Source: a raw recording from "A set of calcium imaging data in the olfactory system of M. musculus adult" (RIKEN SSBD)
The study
The authors use in vivo two-photon GCaMP imaging (Olympus FV1000) in adult mice to compare activity during nasal airflow and during odors, in olfactory sensory neuron (OSN) cell bodies, their axon terminals in olfactory bulb glomeruli, and mitral/tufted cells.

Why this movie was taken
It is trial 1 at airflow rate 50 (probably mL/min) in field posterior2, one of several repeats at rates including 50, 100 and 200. It films OSN axon terminals in glomeruli; the GCaMP variant is not recorded. Both panels show the same 509 x 509 µm field (1.99 µm per pixel). Left: fluorescence in gray, lightly smoothed. Right: dF/F against the mean of 0-9 s, blurred by 4 µm; black no change, red +12%, yellow +32%, white +60% or more, blue -10%, cyan -20%. There are 104 frames, 0.429 s apart, from 0.0 to 44.2 s, as a 3-frame running mean. Stimulus times are not recorded; onset at about 13 s is inferred from other sampled trials, and the end is unknown. Motion and bleaching are not corrected, and single sniffs cannot be resolved; fast flicker or banding may be aliasing.

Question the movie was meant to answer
Does OSN terminal fluorescence change with nasal airflow at this rate, and if so when and in which glomeruli?

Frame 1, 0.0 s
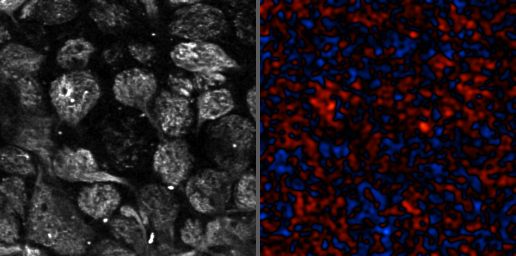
The olfactory sensory neurons (OSNs) are at rest here, before the inferred airflow onset. Their axons leave the nasal epithelium, run in bundles over the olfactory bulb, and end in glomeruli, where they release glutamate onto mitral/tufted and local neurons. From other work, each glomerulus collects axons from OSNs expressing one odorant receptor, so each rounded, grainy neuropil, many roughly 70-100 µm across, is probably one receptor channel. Several taper into tails, probably where axon bundles enter or leave. The dark surroundings are expected to hold periglomerular cells, other tissue and vessels that lack the sensor.

GCaMP reports calcium entering terminals when spikes arrive. Resting brightness differs between glomeruli, which may reflect sensor expression, axon density, depth or resting calcium, so it does not rank their activity. Many OSNs also respond to airflow pressure, in other studies through the same cAMP cascade that odors use; the trial asks which glomeruli receive such a signal.

In dF/F, small rises and falls are intermixed and mostly ignore glomerular borders, as expected for noise around baseline. Slightly stronger positive grains over the bright left glomerulus and one right of centre could be spontaneous or breathing-related input, or slight motion; no glomerulus is clearly activated as a whole.

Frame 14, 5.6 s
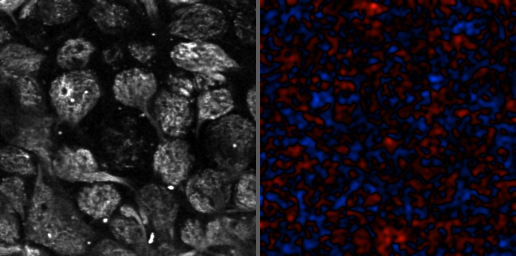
The OSN terminals stay near their resting calcium level, and no glomerulus shows a sustained, whole-territory rise. This is expected if airflow has not yet begun. The extra positive signal over the bright left glomerulus at 0.0 s lasts only about a second, turns partly negative by 1.7-2.6 s, then becomes a mix of gains and losses. That favours noise or slight tissue movement over steady input to one receptor channel, because shared drive to converging axons should raise most of their terminals together.

At 3.9 s a brief crescent follows only the upper edge of a round glomerulus low in the field, again more like a small shift than calcium entry. A weak patch near the lower curved, axon-like process recurs from 3.9 to 5.6 s. It could be spontaneous or breathing-linked firing, but the bright structures beside it make a motion effect just as plausible. Resting fluorescence and glomerular layout are otherwise unchanged, giving a stable baseline for any later response.

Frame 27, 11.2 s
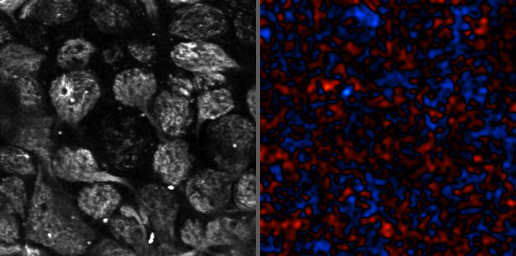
The OSN terminals are still near resting calcium, so there is no sign yet that airflow is driving any receptor channel. The frames after 9 s are informative because they lie outside the dF/F reference window: nearly all glomeruli still stay within a few percent of zero, arguing against a large early response or marked bleaching.

The upper part of the bright left glomerulus gains weakly from 9.4 to 11.2 s, but the rise never fills its territory. By 11.2 s a loss sits at a bright punctum beside the gain, and a similar paired gain and loss appears around another punctum at 7.3 s. Such pairs fit slight tissue displacement, probably from breathing or pulse, better than calcium entry, although weak spontaneous firing could contribute.

The dim glomerulus near the top edge is the exception: it slips below baseline at about 8 s, does not recover, and sinks further from 10 s to 11.2 s. A slow loss confined to one faint territory could be reduced breathing-linked input or a small focus shift. The patch near the lower curved process fades after 5.6 s, so it was not sustained drive.

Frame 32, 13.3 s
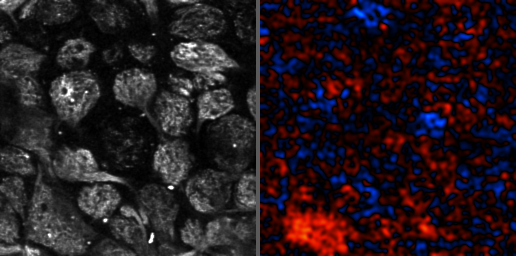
The first convincing OSN response begins in the large, roughly triangular glomerulus at the lower left. Its territory shows no coherent rise through 12.9 s, then much of its broad lower part brightens together at 13.3 s, by roughly 10-15% dF/F. Shared spiking in converging axons, opening presynaptic calcium channels across many terminals, would produce this; tissue shift would more likely give paired edges. The timing fits the inferred airflow onset. The lower end of a dim, tapering glomerulus right of it also lifts by about 5%, so a second receptor channel is probably starting within the same frame. Because of the three-frame average, both steps are probably diluted and their start blurred by about a frame.

Most neighbours stay near baseline, so the signal is not a global brightness change. The first channels may have a lower threshold or better exposure to flow; trace odor in the air is another possibility.

The dim glomerulus near the top edge is still about 5% below baseline but has stopped sinking; reduced input or focus drift could explain its loss. A loss along one side of the round lower glomerulus peaks near 12.0 s and weakens, probably motion.

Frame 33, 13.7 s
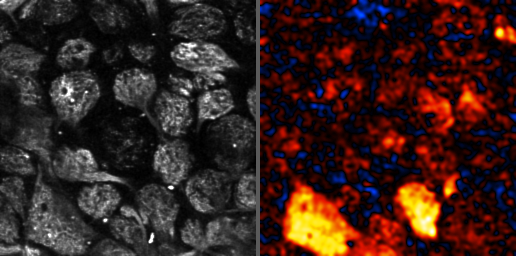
The airflow-timed response is now strong and spreads to more receptor channels. OSN terminals in the large triangular glomerulus climb from about 10-15% to roughly 25-37% dF/F across nearly all its territory. The dim, tapering glomerulus lower right of centre goes from a faint start to about 30-45%, strongest at its lower end, and is now visibly brighter in raw fluorescence. Both rises stop at glomerular borders, as expected if converging axons fire together and calcium enters their terminals.

A glomerulus at the bottom edge joins as a whole at about 10%, and a small site near the upper right edge and a crescent beside the tapering glomerulus also rise. Two glomeruli right of centre gain weakly and patchily, perhaps from fewer spikes. The round glomerulus between the two strong responders stays near baseline, so recruitment is selective, probably reflecting differences in receptor sensitivity or nasal exposure.

The tapering glomerulus was slightly behind the triangular one in the previous frame and has now caught up, but averaging and line-by-line scanning leave any true latency difference uncertain. They may also explain why both first brightened in their lower parts.

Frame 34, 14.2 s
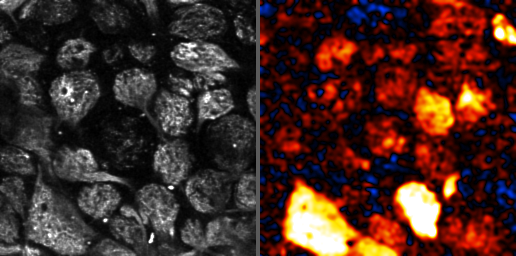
The airflow-timed response is still building and recruiting more receptor channels. OSN terminals in the triangular and tapering glomeruli now reach about 50-60% dF/F or more across most of their territories. GCaMP kinetics and the three-frame average stretch this climb, so it need not mean that firing is still accelerating.

Right of centre, the round glomerulus goes from a patchy gain to a border-filling rise of roughly 25-30%, confirming the weak start at 13.7 s as real input. Its neighbour also strengthens, mostly on one side, perhaps where responsive axons are denser in this optical plane. The glomerulus at the bottom edge climbs from about 10% to 30%, the core of the small upper-right edge site reaches about 60%, and a small glomerulus upper left reaches about 15-20%.

Several others rise only around 10%, while the bright left glomerulus and the round one beside the triangular responder stay mixed. Glomerular brightness at rest therefore does not predict response: some of the dimmest territories are the most strongly driven. This graded order probably reflects different OSN sensitivities or nasal exposure, although trace odor remains possible.

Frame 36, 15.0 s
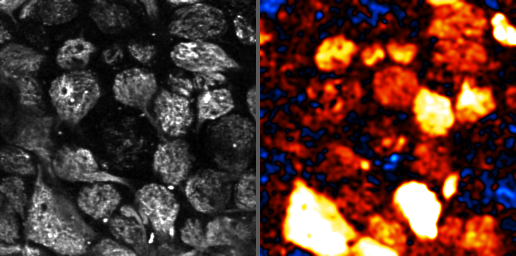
The airflow-timed response is broadening: weakly driven receptor channels are catching up while the early ones stay high. In the upper field, OSN terminals in two small neighbouring glomeruli climb in step from about 6-9% to 20-30% dF/F, and the small glomerulus to their left reaches about 30%. The larger one below them now fills evenly at about 12-16%, so its faint earlier gain was probably real input spread across its axons. Two large upper-right glomeruli and a lower-right pair also strengthen.

The round glomerulus right of centre reaches about 45-55%, and its neighbour's gain spreads across more of its territory. The tapering glomerulus, the bottom-edge one and the upper-right site reach the 60% display limit over much of their areas. The triangular glomerulus is also at the limit, but its raw fluorescence has already stopped rising since 14.6 s, so calcium entry there no longer outpaces clearance.

Later recruitment could reflect weaker drive integrating over several breaths, or simply small signals taking longer to clear noise. Selectivity persists: the bright left glomerulus stays patchy, and the dim central glomerulus, which had gained faintly, is already fading. A right-edge glomerulus moves the other way, falling to about -8%, the first sign that some terminals lose calcium during the response.

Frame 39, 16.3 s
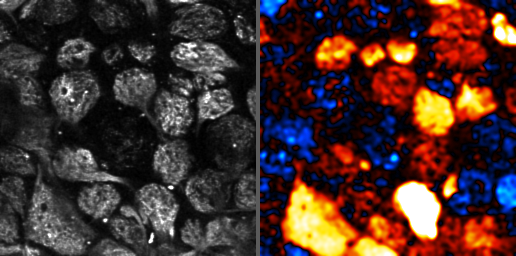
The airflow-timed response has passed its peak in most receptor channels, and activity now diverges between glomeruli. OSN terminals in the triangular glomerulus, the first responder, drop from above 60% dF/F to roughly 40-50%, and the round one right of centre eases to about 33-40%. The tapering glomerulus is still above the display limit, but raw fluorescence shows it peaking near 15.4 s and losing about a seventh of its rise by now. In the small upper trio the left member falls, the middle one crests at 15.9 s, and the right one is still climbing, from about 25% to 36%. These separate time courses argue against the airflow simply stopping. Probable causes are calcium-dependent adaptation of the OSN cAMP pathway, or GABAergic presynaptic inhibition limiting calcium entry.

Losses now develop beside the gains. The right-edge glomerulus deepens to about -16%, a dim territory below the bright left glomerulus falls from near baseline to about -7 to -10% from 15.4 s onward, and the left-edge glomerulus under it slips to about -5%. Weak gains in the bright left glomerulus give way to a mix. These dips could mean less tonic, breathing-linked firing or inhibition, but focus drift or light absorption by increased blood volume could also produce them.

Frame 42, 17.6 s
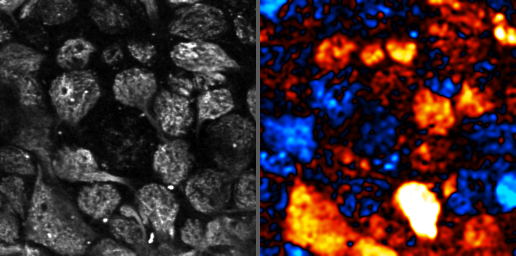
The population response is now declining in most activated receptor channels, though at different rates. OSN terminals in the triangular glomerulus fall steadily from about 40-50% to 24-30% dF/F. The round glomerulus right of centre drops to about 20-25%, the upper trio eases more gently, and the weakly driven glomerulus below it sinks almost to baseline. Calcium clearance is therefore outpacing entry. The tapering glomerulus still exceeds the display limit, but its raw fluorescence shows it declining too: it keeps about two thirds of its peak rise, against one third in the triangular one. Adaptation or presynaptic inhibition remains likely, but so does airflow ending, because channels with stronger input or slower clearance could outlast the rest.

Losses deepen meanwhile. The right-edge glomerulus reaches the -20% display limit, the dim left territory falls past -10%, the left-edge glomerulus below it goes to about -8%, and the bright left glomerulus shifts from mixed to a loss of roughly 5-10% across much of its territory. Reduced breathing-linked firing or inhibition could explain this coherence, as could focus drift or blood absorption. It is not general dimming, because several glomeruli that did not respond stay at or just above baseline.

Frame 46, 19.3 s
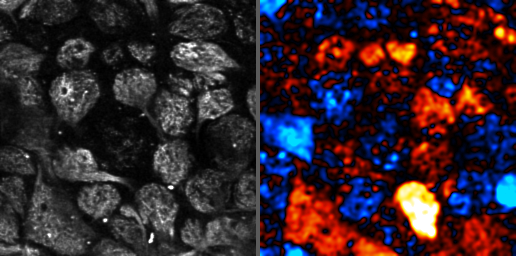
The OSN response keeps decaying, and suppression-like signals are becoming clearer in other glomeruli. Terminals in the triangular glomerulus fall steadily from about 24-30% to 12-18% dF/F, and the round one right of centre eases to about 12-18%. The upper trio declines more slowly, least in its right member. The tapering glomerulus now drops below the display limit over part of its area; raw fluorescence shows that this continues a fall under way for several seconds from a much higher peak. Even so it keeps about 45% of its peak rise, against under 20% in the triangular one, so the two channels do decay at different rates. Weakening spike input, adaptation or presynaptic inhibition would each let calcium clearance dominate.

The dim territory below the bright left glomerulus deepens from about -13% to -16 or -20%, the right-edge glomerulus stays at the -20% limit, and the round glomerulus beside the triangular one shifts from mixed to a loss of about 5-10% across most of its area. These losses largely respect territory borders, while the bright left glomerulus does not deepen, which argues against uniform bleaching. Reduced breathing-linked firing or GABAergic inhibition of terminals is plausible, but local focus drift or blood absorption remains possible.

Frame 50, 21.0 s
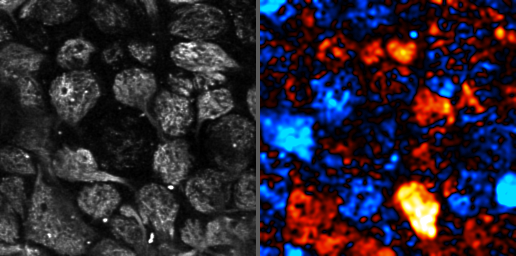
The activated OSN terminals continue to lose calcium, with no sign of a second wave of input. The triangular glomerulus eases from about 12-18% to 8-14% dF/F and becomes patchy. The tapering one falls more clearly, with only its lower end still near the display limit, and the upper trio fades least in its rightmost member. This gradual decay over several seconds fits waning spike input or adaptation at least as well as an abrupt airflow stop, but slow GCaMP kinetics could stretch it.

Meanwhile the losses grow: about -20% now spreads through more of the dim left territory, the right-edge glomerulus stays beyond the display limit, and the round glomerulus beside the triangular one fills more evenly at about -10%. The bright left glomerulus is slightly more negative too. The left-edge glomerulus, by contrast, starts to recover from its shallow loss. Inhibition driven directly by the active glomeruli might be expected to ease with them; prolonged loss of tonic firing, slow blood-volume change or focus drift fits this lag better. General dimming is not the cause, because several glomeruli that did not respond, or responded only weakly, stay within about 2% of baseline while the losses elsewhere deepen.

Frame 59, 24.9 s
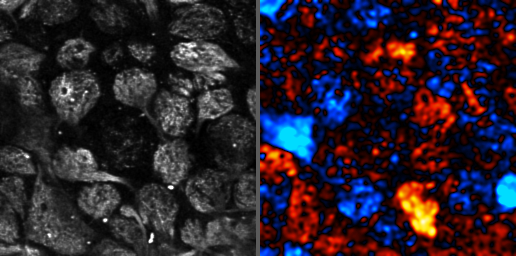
A new receptor channel switches on while the earlier airflow responders lose calcium faster. OSN terminals in the left-edge glomerulus just below the dim territory were mildly below baseline, drift back to it by about 23.6 s, show patchy gains at 24.0 s, then rise together to about 12-22% dF/F by 24.9 s. Such speed across one territory fits renewed spiking in converging axons better than slow focus drift.

At the same moment the tapering glomerulus, whose decline had nearly levelled from 21.9 to 23.2 s, drops steeply and loses about a third of its remaining rise between 23.6 and 24.9 s, ending near 25-40%. A channel letting go just as another turns on, about 10-11 s after the main onset, fits airflow ending near 24 s, with the left edge giving an off-response or rebound from suppression. Repeat trials in this field show the same pair of changes at the same time, so spontaneous firing is unlikely; late odor arrival or a breathing change remains possible.

The triangular glomerulus is patchy and near 5-10%, and only the rightmost of the upper trio stays clearly raised. The dim territory and the right-edge glomerulus remain near -20%. The bright left glomerulus recovers slightly, so the losses have separate causes or time courses.

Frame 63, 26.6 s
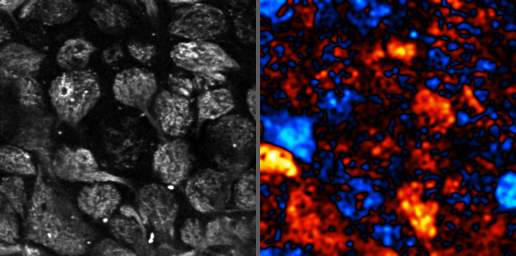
A second, weaker phase of OSN input is emerging, and it uses a different mix of receptor channels from the main onset. Terminals in the left-edge glomerulus climb from about 12-22% to 30-50% dF/F, filling their territory and brightening in raw fluorescence. This sustained gain over about 2 s confirms real calcium entry, rather than a one-frame burst.

The triangular glomerulus, an early responder, stops decaying and refills from a patchy 5-10% to about 9-14%, and the round one right of centre also strengthens slightly. The tapering glomerulus keeps falling, to about 17-27%, so the drive is selective. Airflow ending, a change in breathing or late odor could each cause this; the tapering channel's sudden faster fall at the same time favours the first.

The strongest losses ease together, in the dim left territory, at the right edge and beside the triangular glomerulus. Returning tonic firing or relief of inhibition would fit, and their turning with the new rise suggests one common trigger; a slow optical or blood-volume recovery could contribute, but such small shifts cannot explain the left-edge rise.

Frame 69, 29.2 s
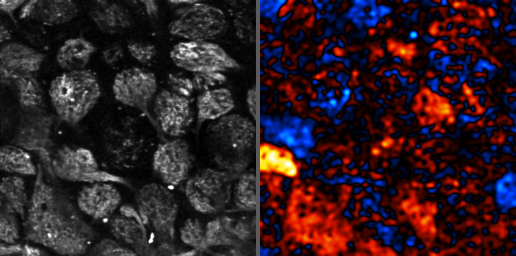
The second phase of OSN input has settled into a plateau in its leading channel. Terminals in the left-edge glomerulus hold near 30-35% dF/F, with about 50% in their brightest part, peaking at 27.9 s and barely lower at 29.2 s. Common GCaMPs usually decay within a second or two, so spikes probably keep bringing calcium in. A sustained off-response, renewed breathing-linked drive or lingering odor fits this better than one brief burst.

The triangular glomerulus fills more evenly at about 11-16%, confirming its modest second rise, while the round one right of centre merely holds. The tapering glomerulus falls to about 10-16% and the rightmost of the upper trio also fades, so the main response is still clearing there.

Losses shrink steadily: the dim territory and right-edge glomerulus reach about -10%, and the round one beside the triangular responder becomes mixed. Tonic firing may be returning, or blood volume or focus recovering. A thin loss under the axon-like tail of the glomerulus above that round one, with a gain along the tail itself, is probably slight displacement.

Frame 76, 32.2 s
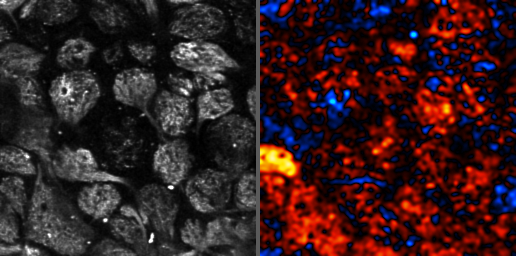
The second phase of OSN input has passed its plateau but is fading slowly. Terminals in the left-edge glomerulus ease from about 34-51% to 28-40% dF/F while still filling their territory, so calcium clearance now slightly exceeds entry. A decline this gradual suggests that some firing continues with adaptation or falling drive, rather than input stopping abruptly.

The triangular glomerulus holds at about 10-15%, a little patchier, and the round one right of centre stays near 10-17%. The tapering glomerulus decays to a patchy 7-13%, so its main response is almost cleared.

The dim left territory recovers from about -10% to patchy, shallow losses, and the right-edge glomerulus also weakens. Faint gains of 5-10% spread over several lower-right and upper-right glomeruli. Returning breathing-linked firing could do both, but so could a slow recovery in focus or blood volume. The thin loss under the tail of the glomerulus above the round one persists, which fits a lasting displacement of about half a micrometre.

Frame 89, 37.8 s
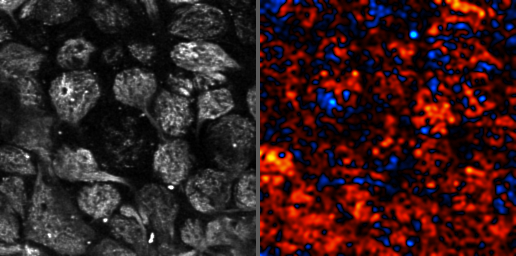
The second phase of OSN input is now waning in its leading channel. Terminals in the left-edge glomerulus fall from about 28-40% to 16-25% dF/F and become patchy; they have taken roughly 9 s from their peak to lose half their rise. GCaMP decay alone would probably be faster, so dwindling or adapting spike input is likely.

The triangular glomerulus and the round one right of centre hold weak, patchy gains near 8-16%, perhaps from low, continuing drive. The tapering glomerulus is now hard to distinguish from the faint gain around it.

The dim left territory returns almost to baseline, and the round glomerulus beside the triangular one goes from mixed to a partial gain of about 8-13% from 35.2 s. This reversal argues against bleaching and fits returning tonic firing, but focus recovery remains possible. Displacement has not disappeared: the axon-like tail just above carries parallel gain and loss, and a new gain late in the interval follows only the upper edge of a top-right glomerulus.

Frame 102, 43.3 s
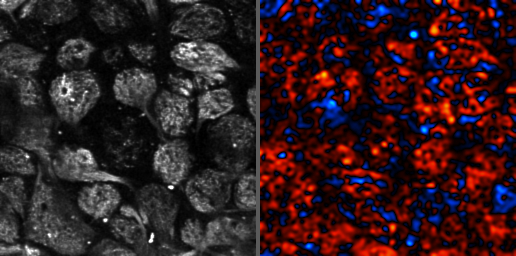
The second phase of OSN input is almost over, and the terminals are returning toward resting calcium. In its leading channel, the left-edge glomerulus, dF/F falls gradually from about 16-25% to a patchy 8-13% by 43.3 s, now barely above its surroundings. The triangular glomerulus and the round one right of centre also weaken to scattered gains of about 10%, so any continuing drive is small. No channel shows a new coherent rise, and resting layout is unchanged.

The round glomerulus beside the triangular one loses its interior gain, leaving a rise along its upper edge and a loss along its lower edge. The partial gain I linked to returning tonic firing was therefore probably at least partly displacement. The bright left glomerulus likewise pairs a gain above with a loss toward its tapered lower end. A lower-right edge glomerulus turns more negative, perhaps from reduced firing or focus drift.

Overall, this trial shows a selective response near 13.3 s, then a separate second phase beginning near 24 s. The trigger of the second phase is not recorded, but its timing fits the airflow stopping.

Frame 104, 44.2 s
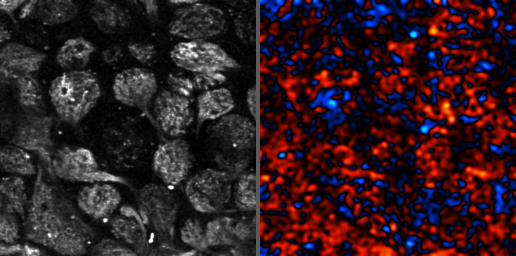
The OSN terminals stay close to resting calcium, and no glomerulus starts a new response in this last second. In the left-edge glomerulus, the leader of the second phase, only a weak, patchy gain near 10% dF/F remains, little above its surroundings; the triangular and round right-of-centre glomeruli are similar. That could be residual firing or calcium, but slow drift would look the same. The grainier final pattern is not extra activity, since the running mean probably has fewer frames to average at the end.

The bright left glomerulus keeps its gain above and loss below, with the loss spreading slightly upward, which fits displacement better than inhibition. The lower-right edge loss weakens and fragments, so the deepening I noted at 43.3 s was not a lasting fall in firing.

So terminal calcium did rise selectively around the inferred onset and largely recovered, but one trial cannot separate airflow from trace odor or explain the late phase.

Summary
OSNs send axons from the nasal epithelium to olfactory bulb glomeruli, each probably pooling axons that express one odorant receptor. Spikes open presynaptic calcium channels, and GCaMP reports the calcium that enters. From 0 to 12.9 s the terminals stayed near rest. At 13.3 s, near the inferred airflow onset, a large triangular glomerulus brightened, with a faint start in a tapering one. Several others joined by 15.0 s, while many stayed near baseline. The tapering, triangular, bottom-edge and upper-right edge territories reached the 60% dF/F display limit over much of their areas.

Most channels peaked at 14.6-15.9 s and then declined at different rates, probably through adaptation, presynaptic inhibition or weaker input. Meanwhile several other glomeruli darkened, the strongest to -20% or beyond. Around 24 s the slow decline of the tapering glomerulus suddenly steepened, and a left-edge glomerulus, until then slightly suppressed, switched on. It held about 30-35% (50% at its brightest) until 29.2 s and faded slowly, while the losses recovered. By 44.2 s most terminals were near baseline, with small residual changes that partly reflect a displacement of about half a micrometre.

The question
Yes for a change in fluorescence; probably for airflow as its cause. The baseline is nearly flat at 0.0-12.9 s, and selective, border-filling rises appear at 13.3-15.0 s. The strongest are in the tapering, triangular, bottom-edge and upper-right edge territories; weaker ones are in the round glomerulus right of centre, its neighbour and the small upper trio. Decreases start at 15-16 s and are clearest at 19-24 s. A left-edge response is strongest at 26.6-29.2 s.

Three repeats at rate 50, and single trials at 100 and 200, show the same early and late channels and the same principal losses, so the pattern is tied to the trial's timing rather than spontaneous. At 200 the triangular glomerulus stays raised until about 23.6 s and then falls sharply, which suggests that airflow lasts roughly 10 s and that decay before then is adaptation. The movies still cannot exclude trace odor or altered breathing, because stimulus times are inferred and no zero-flow trial was examined.

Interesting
1. A late channel. The left-edge glomerulus dips during the response, then rises near 24 s as the tapering one lets go. An off-response or rebound from suppression is the best fit; late odor is possible. I am confident that calcium rose and that it repeats, less so of its trigger. Vary airflow duration, with recorded valve and breathing signals.

2. Territory-specific losses. The dim left territory and a right-edge glomerulus fall to about -20% or beyond, begin to recover near 25 s and repeat across trials. Neighbouring silent glomeruli and the background do not darken, so bleaching is excluded, and the small tissue displacement persists while the losses recover. Glomeruli in awake mice carry tonic activity driven partly by airflow-evoked OSN spikes [PMC13116878], so reduced firing is plausible; GABA-B receptors on OSN terminals also tonically limit release [PMC13223235]. Confidence in suppression is moderate, since blood volume and depth shifts are not measured. Image a calcium-insensitive reference fluorophore alongside GCaMP, then block GABA-B receptors.

3. Different decay rates. All strong channels start falling by about 16 s, but the triangular glomerulus loses half its rise in about 2 s, the tapering one in 3.4 s and the rightmost of the upper trio in 5.6 s. Raw fluorescence, free of the display limit, shows this clearly; its cause, whether drive, adaptation or presynaptic inhibition, is uncertain. Compare with OSN cell-body imaging, and test whether decay changes under GABA-B block.

